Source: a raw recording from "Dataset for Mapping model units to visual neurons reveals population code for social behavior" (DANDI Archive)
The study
The authors ask how the types of lobula columnar (LC) neurons, which carry visual signals from the fruit fly's optic lobe to its central brain, together encode the sight of a female and guide male courtship. They silence LC types in courting males, train a neural network model on the behaviour, and image calcium in five types (LC6, LC11, LC12, LC15, LC17).

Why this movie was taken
It is one of many recordings collected to measure LC responses to visual stimuli. A head-fixed male, 4-7 days old, on an air-supported ball saw moving spots and an animated female on a screen to its right. The tissue is an optic glomerulus, the massed axon terminals of one LC type, not named in the file. Left: GCaMP6f fluorescence (brighter when calcium rises). Right: smoothed rise above each pixel's 25th percentile in this clip. Single-plane two-photon imaging; 200 frames, 0.3 s apart, each averaging 15 raw frames; an excerpt from mid-session. Sideways motion was corrected; depth motion and bleaching were not. Stimulus times and scale are not recorded; the picture may be rotated or mirrored.

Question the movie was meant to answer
Does calcium in these terminals change during the visual session, and if so when and where?

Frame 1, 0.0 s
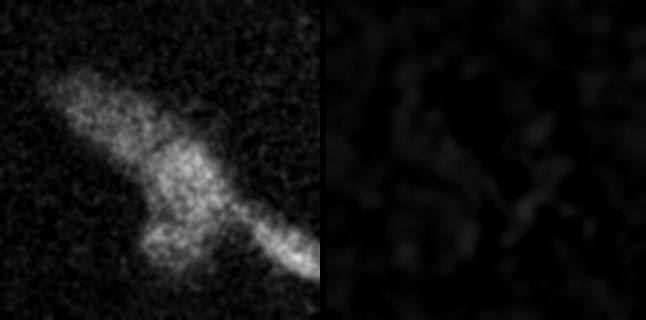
The terminals of one LC cell type are near their resting calcium level as the clip opens. Each LC neuron spreads dendrites over a small patch of the lobula, where it pools inputs about local features such as a moving object. It then sends an axon to the central brain, where axons of the same type converge into a glomerulus. In other work, many LC types largely lose the eye's spatial map there, so a visual response may appear across much of the terminal mass rather than at one spot.

Here the terminals form an elongated, lobed neuropil, joined through a narrow neck to a compact strand that is probably the incoming axon bundle. The strand and central lobe have the strongest GCaMP6f signal, but this probably reflects dense packing, indicator expression or focus as much as calcium. The change map is the better guide: it shows only faint patches that do not follow the glomerulus, close to each pixel's low reference level and consistent with noise.

During terminal depolarisation, calcium entering through voltage-gated channels triggers transmitter release, so a rise would report visual drive reaching the output synapses. The experiment asks whether spots or a fictive female evoke such rises; whether a stimulus is on screen now is unknown.

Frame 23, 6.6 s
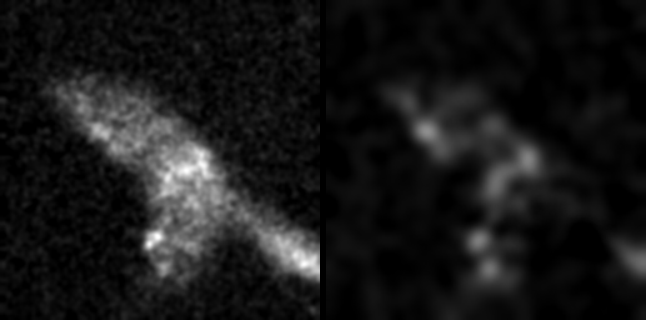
Calcium has now risen in many of the terminals, the first clear activity in the clip. The glomerulus stayed at its low level through 6.0 s and showed only a weak rise in the arm and central lobe at 6.3 s, so most of the rise came within the last 0.3 s. It is strongest in separate hot spots running from the arm, the lobe reaching toward the far end, through the central lobe to the outer lower lobe, with a weaker rise across much of the tissue between them.

This pattern suggests that a set of LC neurons fired, and that depolarisation opened calcium channels in the swellings along their branching axons, where transmitter is released. Calcium has also risen in the strand, which fits its being the incoming axon bundle. In most LC types single axons place boutons throughout the glomerulus (PMC5293491), so spots that span it could come from few axons, but the movie cannot count them. A small object crossing some receptive fields could do this. That is a guess, since stimulus times are unknown and spontaneous firing is possible. A depth shift is less likely, because the glomerulus largely keeps its outline.

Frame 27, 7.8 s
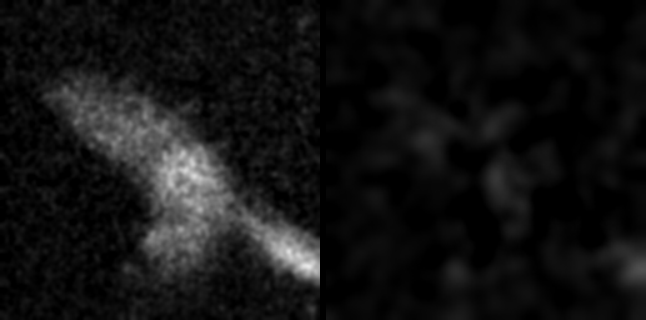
The active terminals have finished a brief but sizeable calcium transient and are nearly back to rest. Calcium kept rising until 6.9 s, when the hot spots became linked by a winding path through the central lobe to the outer lower lobe. By then more than half of the glomerulus was clearly raised around them. The linked path fits swellings along the branches of shared axons, but so wide a rise probably involved several LC neurons rather than one.

The spots then faded in place, losing roughly 60% of their rise by 7.5 s and most of the rest by 7.8 s. Firing therefore probably stopped or dropped sharply near the peak: calcium channels closed, and pumps and exchangers cleared the calcium. GCaMP6f itself takes a few tenths of a second to dim, so calcium probably fell faster than the signal. The strand held its peak level at 7.2 s, when the terminals had already lost a third or more, and is still slightly raised at 7.8 s, perhaps because axons clear calcium more slowly, or because other axons there were active.

The glomerulus keeps its outline, which again favours activity over depth drift. Such a short event would suit a passing object, but could also be spontaneous.

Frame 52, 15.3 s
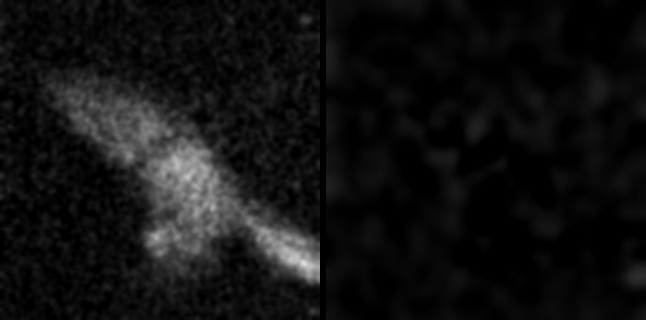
The terminals mostly rest through this interval, broken by a weak echo of the first transient and one brief local rise. At 8.4 s calcium climbs slightly again in the central lobe and strand, then sinks; the strand reaches its low level only near 10 s, about two seconds after most terminals. A few axons may have fired on weakly, or the strand's axons may clear calcium more slowly.

At 11.7 s calcium rises in the outer lower lobe, with a patch in the neck, and at 12.0 s the strand is raised too; by 12.3 s all of this has gone. The lower lobe also shows a sharper knob and ring in GCaMP6f, while the arm and central lobe hardly change. Weak firing of an axon with boutons there is possible and the strand's rise favours it, but a slight depth shift could bring the same boutons into focus.

After that the population returns to a stable low level. Either no effective stimulus reached these receptive fields, or any stimulus shown was not one this LC type prefers; the recording cannot separate these. Brightenings at the strand's outermost end at 12.9 and 15.0–15.3 s leave the rest of the strand unchanged and lie at the mirrored picture border, so they say little about its calcium.

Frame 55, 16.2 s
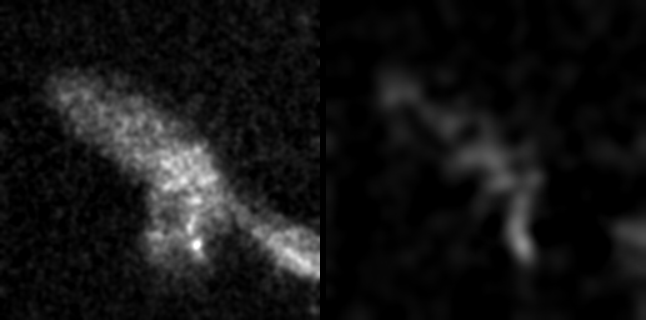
A second clear calcium transient has begun in a subset of the terminals, about nine seconds after the first. The terminals are still near rest at 15.6 s. By 15.9 s a single spot in the lower lobe leads, with weaker patches above it, and by 16.2 s a branching path links the far end, central lobe and lower lobe. In GCaMP6f the lower lobe now shows a bead on a thin process, probably a synaptic swelling on one axon branch, which suggests that one or a few LC neurons are firing.

Conduction across a glomerulus should take only milliseconds, so the spot's lead is not conduction; small swellings rich in calcium channels probably just rise above noise first. The strand rises too, as expected of active incoming axons.

The route is not that of the first event. The bead lies on the strand side of the lower lobe, whereas the first event lit boutons along the opposite, outer edge, which now stay at rest; the hot spots in the arm also differ. Different LC neurons are therefore probably active, as a stimulus in another part of the visual field could produce, although a depth shift could bring other axons into view and spontaneous firing remains possible.

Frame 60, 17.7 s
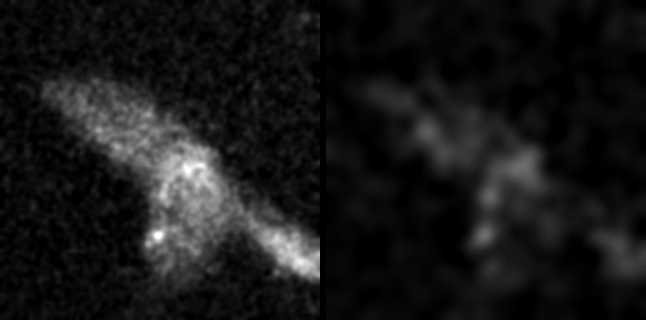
The second transient ends within about 0.6 s, and a new one then rises along a different set of terminals, the set used by the first. After 16.2 s the branching path fades in place; the lower-lobe bead is the last to dim, still visible at 16.5 s and gone by 16.8 s, as expected if firing stopped and calcium was cleared.

From 17.1 s calcium climbs again in the central lobe, the arm toward the far end and the strand. In the lower lobe, swellings along the outer edge now lead: two separate spots at 17.4 s become a beaded chain joined to the central lobe by 17.7 s, while the earlier bead rises only weakly. The arm spot, the central-lobe path and this outer chain closely repeat the pattern of 6.9 s, at lower strength. The LC neurons active then have therefore probably fired again, and those active at 16.2 s are others. A moving object entering a neighbouring receptive field could cause such a switch, but so could independent spontaneous firing.

The lower lobe's outline changes slightly, so a depth shift may help reveal the outer beads. The simultaneous rises elsewhere, including the strand, still favour real activity.

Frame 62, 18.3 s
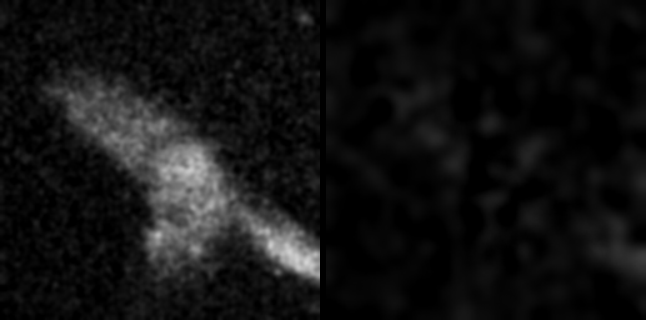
The third transient has ended, and the terminals are back near rest within about 0.6 s of its strongest frame, so each burst of calcium here is brief. The lower-lobe chain dims first, mostly gone by 18.0 s, while patches persist in the central lobe and the arm toward the far end; by 18.3 s these have sunk to noise level. Firing probably stopped just after 17.7 s, and pumps and exchangers cleared the calcium about as fast as GCaMP6f can report.

In the second transient a lower-lobe bead was the last to dim, so swelling size alone does not set the order of decay; different neurons may have stopped firing at slightly different times. A depth shift could also hasten the bead's loss, but the arm and central lobe fade too.

Only the strand stays raised, as after the first transient. This makes slow clearance in thicker axons somewhat more plausible again, though the strand's strong resting signal also makes its fluctuations larger.

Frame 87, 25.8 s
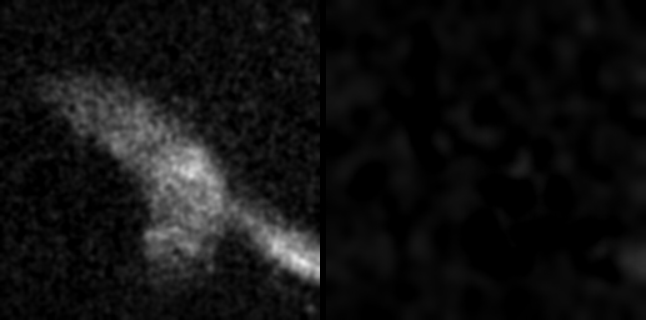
The terminals stay mostly at rest, broken by one more brief calcium transient, the fourth clear one, about six seconds after the third. They are quiet at 22.8 s and the lower lobe begins to rise at 23.1 s. At 23.4 s calcium is raised in two neighbouring swellings of the lower lobe, a curved path along the strand side of the central lobe, a weak spot in the arm and part of the strand; by 24.6 s only traces remain. The outermost lower-lobe swelling also stands out in GCaMP6f, so calcium probably entered a bouton there.

A sparse, branching set of terminals rises, matching neither the route of 6.9 and 17.7 s nor that of 16.2 s, so yet another LC neuron or small group probably fired briefly. The uneven gaps between events do not suggest a regular stimulus cycle, but irregular object passes or spontaneous firing could each produce them.

The strand is still raised at 24.0 s, when the lower lobe has fallen to half its peak, and reaches its low level by 24.9 s, a small further hint of slower clearance there. The brightening at its outermost end at 25.8 s lies at the mirrored picture border, while the rest of the strand stays at rest.

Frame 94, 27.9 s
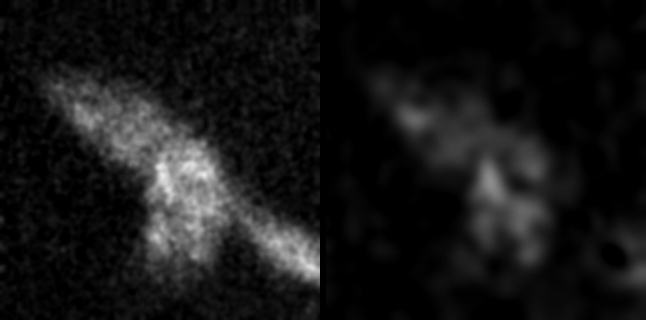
A much broader group of terminals has now become active, less than a second after a fifth sparse transient. That transient began at 26.7 s as a diffuse rise in the lower lobe. By 27.0 s calcium had risen in a spot in the arm, a branched path through the central lobe and a bright lower-lobe bead on the side away from the strand, a layout that resembles the events at 6.9 and 17.7 s, so the same LC neurons may have fired again. It had weakened by 27.3 s and was near rest at 27.6 s.

Within the next 0.3 s calcium climbs through most of the arm and central lobe and into the lower lobe. It peaks in a wedge of the central lobe, with diffuse signal between the hot spots. Its extent already approaches that of the first event's peak. Probably several LC neurons fired nearly together, their overlapping axons filling in the gaps. A larger or more effective stimulus crossing many receptive fields could do this, as could a shared spontaneous input.

The lower lobe also looks more divided in GCaMP6f, so a depth shift may contribute, but it would not easily explain such a widespread rise. The strand rises only patchily, so it is an unreliable readout of how many axons are firing.

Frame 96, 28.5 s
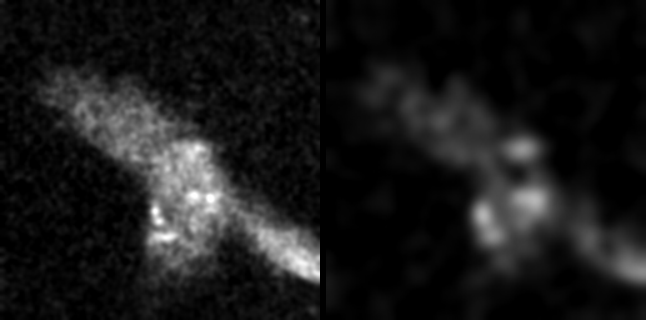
The active terminals carry still more calcium, and within 0.6 s the response both reaches its widest and shifts toward a few intense swellings, so the set of firing axons is probably changing rather than simply shutting off. At 28.2 s calcium peaks across the glomerulus, about as high and as widely as at 6.9 s but in a different pattern, and the earlier wedge in the central lobe has already weakened. By 28.5 s most of the glomerulus is still raised and the arm has lost about a fifth of its rise, while calcium is strongest at the top of the central lobe, in a pair of beads near the neck and in a short beaded chain along the lower-lobe edge away from the strand.

These beads are sharp in GCaMP6f and are probably boutons of strongly driven LC neurons, standing out as weaker neighbours begin to clear their calcium. A moving object passing between receptive fields could do this, as could staggered spontaneous firing. A depth shift may sharpen the beads too.

The strand now rises, joined at 28.2 s to the central lobe by a faint band, which supports its being the incoming axon bundle. It peaks about 0.3 s after the arm, which may reflect slower calcium build-up in thicker axons.

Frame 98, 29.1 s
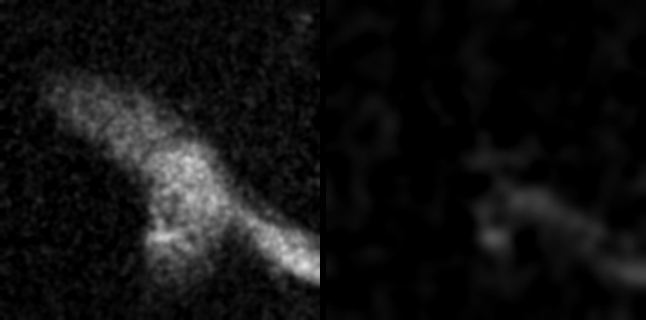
The terminals have lost most of this broad calcium response about 1.2 s after it began, though not all of it. All the strongly active swellings weaken together by 28.8 s, while the arm dims to scattered patches. By 29.1 s the arm and the top of the central lobe have sunk to about noise level, but the beads near the neck keep about a third of their peak rise. Most of the active neurons therefore probably stopped firing around 28.5 s, and pumps and exchangers cleared their calcium; the abrupt final drop in the arm may also owe something to a depth shift, since the sharp beads vanish from GCaMP6f too.

One lower-lobe bead outlasts its partner in the same chain. If both sit on one axon, individual boutons differ in calcium load or clearance; otherwise their neurons stopped at different times.

A faint band still runs from the neck beads through the neck into the strand. It fits residual calcium in incoming axons and again favours slower clearance there, though slight movement could contribute.

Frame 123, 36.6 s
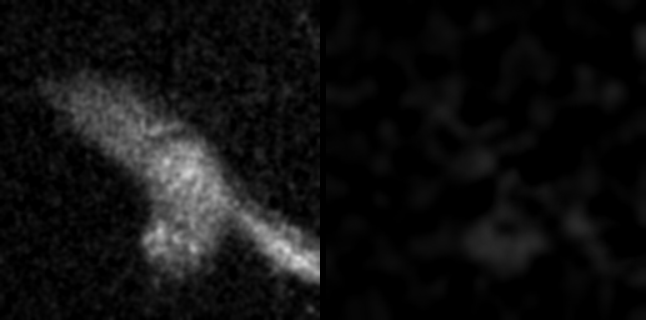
The terminals settle after this broad response, but unevenly: the arm falls to its low level at once, while the lower lobe and neck stay slightly raised, by roughly a tenth of their brightness, until about 33 s. No strong event follows up to 36.6 s. Weak continued firing of a few axons could hold calcium up there, but the arm is also slightly dimmer than before the event, so a small depth shift that favours the lower lobe is at least as likely.

Within this low signal, the lower-lobe bead that outlasted its partner weakens by 30.3 s but is faintly raised again at 30.9 s. From 32.1 to 33.0 s a spot appears on the strand side of the lower lobe, near the bead that led the transient at 16.2 s and about half as strong. The same bouton may have been weakly active again, though without a branching path through the glomerulus this is unproven.

By 36.6 s a diffuse lower-lobe patch returns, while GCaMP6f also shows a thin process where the arm meets the central lobe, which again suggests a small depth shift. The strand fades by 30.3 s and is weakly raised again around 31 s, so its residue could be slow clearance or renewed firing.

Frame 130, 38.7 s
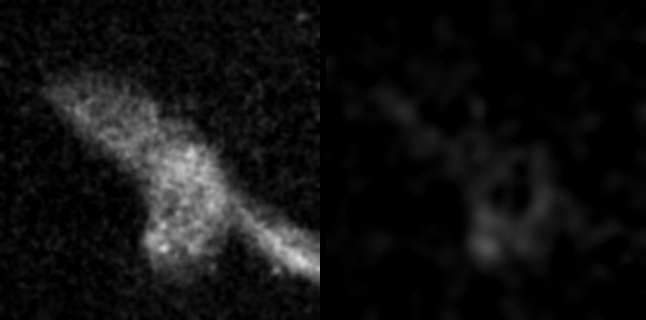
The terminals stay mostly at rest until 38.4 s, then at 38.7 s a sparse set of them shows what may be the start of another transient. Calcium is raised in a bead on the outer lower lobe, away from the strand, in a second spot just above it, and along a faint path that loops around the central lobe and continues into the arm. This connected layout resembles the earlier events and suggests that one or a few LC neurons are beginning to fire. The rise is weak and seen at only one moment, so it needs to persist or grow to be convincing. Small beads also sharpen in GCaMP6f there, so a slight depth shift could contribute.

The diffuse lower-lobe patch at 36.6 s strengthened at 36.9 s, along with patches in the central lobe and strand, and was gone by 37.2 s. Weak, brief firing is now somewhat more plausible there, though a depth shift remains possible. A fainter rise near the outer bead at 38.1 s had also gone by 38.4 s.

The strand stays within its resting range, even at 38.7 s, so so weak an event is not yet visible in the incoming axons.

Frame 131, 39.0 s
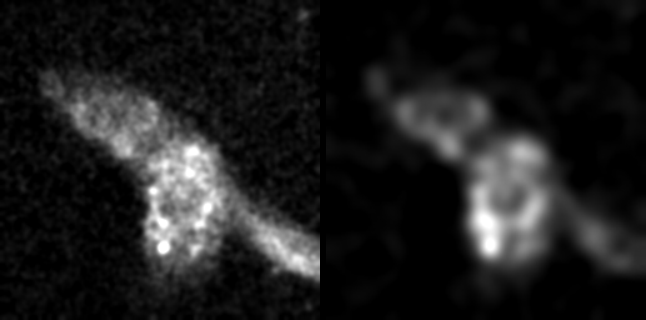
The LC terminals have entered a broad calcium response, so the weak rise at 38.7 s was its beginning rather than another sparse event of one or a few neurons. Within 0.3 s calcium climbs through the arm, central lobe, lower lobe and strand together. The outer lower-lobe bead that led at 38.7 s is now among the strongest, along with a second swelling just above it, and the faint loop around the central lobe has filled in as a chain of bright beads.

Many of these beads are sharp in GCaMP6f and are probably boutons where spikes have opened calcium channels. Calcium rises less in the cores of the central lobe and arm than around them, perhaps because the active boutons lie mainly near the edges. Probably several LC neurons are firing nearly together, driven by an effective stimulus or a shared spontaneous input. A depth shift may sharpen some beads, but the strand's simultaneous rise favours spikes arriving along incoming axons.

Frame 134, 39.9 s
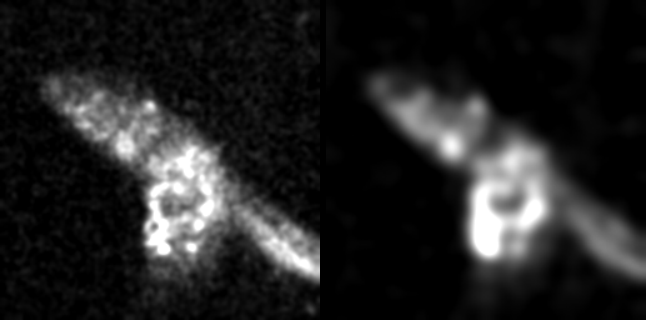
The LC terminals keep firing and then surge to their strongest calcium so far, about twice the mean rise of the events at 6.9 and 28 s. The response is still growing 1.2 s after its first sign, about when the broad event near 28 s had already mostly ended. Calcium in the central and lower lobes holds or dips slightly at 39.3 and 39.6 s, while the arm climbs further by 39.3 s and the strand by 39.6 s. By 39.9 s it jumps along the lower-lobe edge away from the strand, around the central-lobe ring and in a bead where the arm meets the central lobe. A second burst, or newly recruited neurons, probably added calcium before the first load had cleared. A prolonged stimulus could sustain such drive, as could spontaneous input shared by many neurons.

The ring's core rises less than half as much as the boutons around it. LC terminals do lie there, since the core rose as strongly as its surroundings at 28.2 s, so the neurons driven now are probably not the same set. Beads blur at 39.6 s and sharpen at 39.9 s, so a depth shift probably exaggerates the dip and jump, but the arm and strand also rise, favouring real activity.

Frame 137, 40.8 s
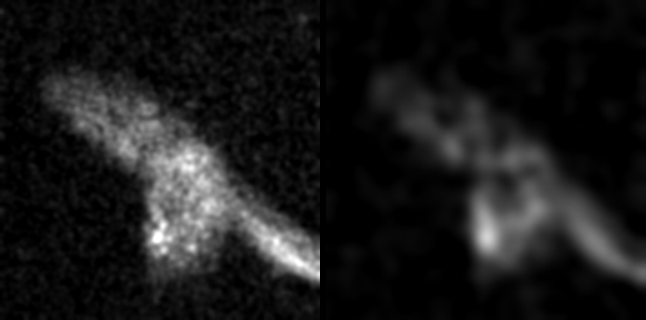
The LC terminals hold near their peak until 40.2 s, then most stop being driven and their calcium falls steeply. At 40.2 s a cluster of boutons in the outer lower lobe still intensifies as the arm and parts of the central-lobe ring weaken, so the active axons are not all changing together. By 40.5 s the arm and central lobe have dimmed, and by 40.8 s, about two seconds after the response began, the arm and central lobe have lost more than half of their peak rise. What remains is still considerable, about the average level at the height of the event at 28.5 s. Pumps and exchangers probably cleared calcium once firing dropped; a depth shift may exaggerate the loss, since beads also blur in GCaMP6f.

The outer lower-lobe boutons fade last and still hold more than half of their peak, probably because they carried the largest calcium load or their neurons fired longest. The strand falls least, keeping about two thirds of its peak, and now rivals most terminals, strengthening the case for slower clearance in axons.

As the ring fades, GCaMP6f shows labelled tissue across its core, which fits LC neurites there that were simply less active.

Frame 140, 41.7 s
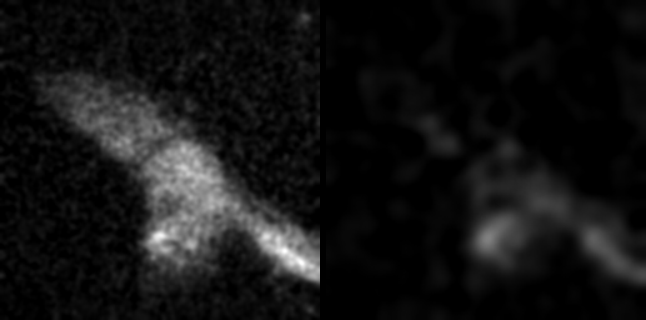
The LC terminals finish clearing the calcium from their strongest response, except in the outer lower lobe, where the decline stalls. The arm and the central-lobe ring weaken sharply by 41.1 s and are reduced to faint patches by 41.7 s, as expected once most of these neurons stopped firing and pumps and exchangers caught up. The outer lower-lobe boutons also dim by 41.1 s, but then hold at a modest level.

Simple clearance of a larger load should keep falling, so a few axons there may still be firing weakly. A depth shift is a serious alternative: the raised patch changes from an upright streak to a curved one, while GCaMP6f shows the lower lobe retracting from the strand side and a dark cleft appearing between arm and central lobe. My explanation that this site fades last because of its calcium load is therefore less secure.

The strand stays raised while most terminals near rest, which again fits slower clearance in axons, though the same shift could contribute.

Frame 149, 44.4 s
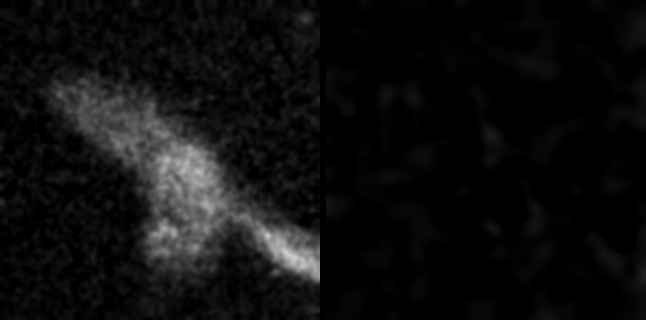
The LC terminals finally return to rest, but only after weak, uneven calcium persists in the lower lobe for about two and a half seconds beyond the main fall. The lower-lobe patch spreads thin at 42.0 s, concentrates again around an outer bouton from 42.6 s with a small maximum at 42.9 s, then weakens through 44.1 s. Small spots also appear near the top of the central lobe at 43.5 and 43.8 s, with matching bright GCaMP6f points.

Clearance alone should give a smooth fall, so a few axons may have kept firing weakly as the larger load was pumped out. However, the outer bouton blurs and sharpens in GCaMP6f as the patch comes and goes, so small depth shifts probably cause much of the unevenness. The final step fits this: between 44.1 and 44.4 s the lower lobe, central lobe and strand all drop to the floor together, faster than the decline before it.

The strand declines slowly from 42.0 s and reaches rest with the lower lobe, though well after the arm, so slower clearance in axons is possible but not separable from weak continued firing in both.

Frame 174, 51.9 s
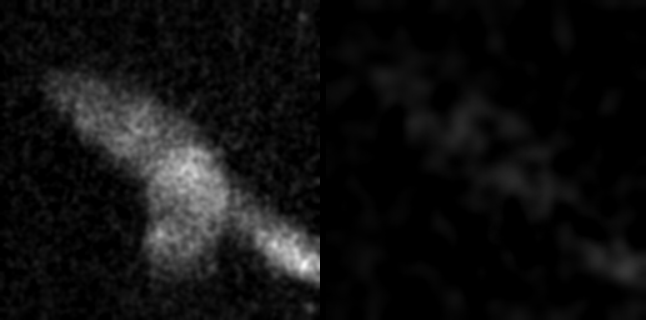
The LC terminals stay near rest with no strong population response, but weak calcium keeps flickering in places, so the return to rest at 44.4 s was not final. At 45.6 s calcium is modestly raised across the lower lobe, most in the outer boutons, with a faint ring above it in the central lobe; this is gone by 45.9 s. From 45.9 to 46.5 s the arm brightens instead, while the lower lobe sinks to its floor and the strand dims below its usual brightness until 46.2 s. Opposite changes of this kind are better explained by a depth shift or tilt than by calcium.

At 47.7 s an outer lower-lobe bouton rises again, along with patches through the central lobe, arm and strand, and this fades over the next half second or so; smaller flickers follow at 48.9 and 50.4 s. The bouton is sharp in GCaMP6f at 45.6 and 47.7 s and less distinct by 49.5 s, so weak firing of a few axons and small depth shifts remain hard to separate. Its repeated involvement may mean one LC neuron is more excitable or more often driven, or simply that it lies at the edge of focus.

By 51.9 s only a faint, diffuse rise remains in the arm, central lobe and strand. Bleaching would lower the signal, so it cannot explain this; slight movement could.

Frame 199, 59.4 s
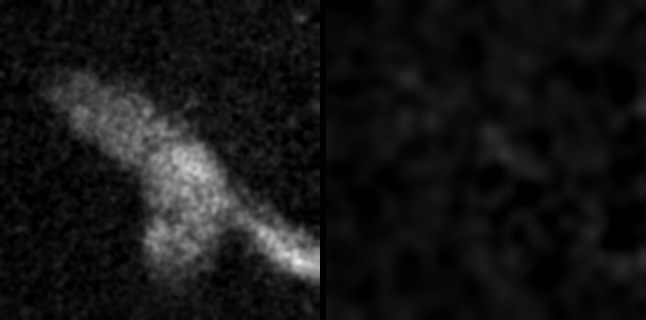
The LC terminals settle to rest after one more weak, local rise in calcium. From 52.5 to 53.7 s calcium is modestly raised on and off in the lower lobe, along the upper central lobe and through the neck into the strand, with at most a faint change in the arm. The outer lower-lobe bouton is again bright in GCaMP6f, so a few axons probably fired weakly for about a second, though a depth shift could bring the same bouton into focus. By 54.3 s most of this is gone, apart from a faint flicker in the lower lobe at 54.6 s.

Later patches, such as a small spot atop the central lobe at 55.8 s, do not build into a branching path. By 59.4 s the faint signal extends beyond the glomerulus, as noise would. The flicker at 51.9 s therefore did not herald another population response.

The terminals were driven strongly around 7, 28 and 39–40 s, the last by far the strongest, among sparser events. Without stimulus times, visual drive and spontaneous firing remain inseparable.

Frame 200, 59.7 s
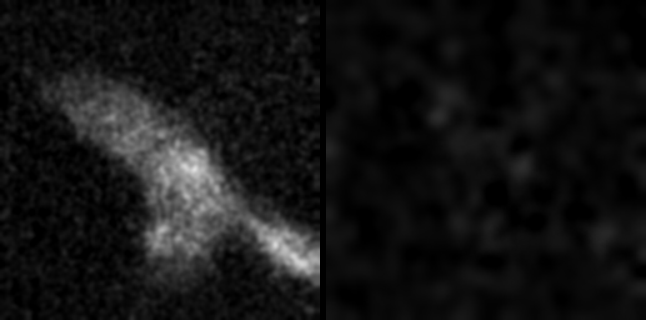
The LC terminals stay at rest as the clip ends, with no sign that another transient is starting. The faint band along the central lobe at 59.4 s is gone 0.3 s later, replaced by weak separate spots in the arm, the central lobe and the strand. These are no stronger than patches outside the glomerulus and form no branching path, so they are most likely noise. The outer lower lobe looks slightly sharper in GCaMP6f without a matching calcium rise, which fits a small depth shift rather than firing.

The population therefore ends near the low level at which it began, so even its strongest response, near 40 s, left no lasting rise in calcium that this map can detect. Probably few of these neurons are firing now, and calcium-triggered transmitter release is low. Whether the screen is empty or shows something this LC type ignores cannot be told.

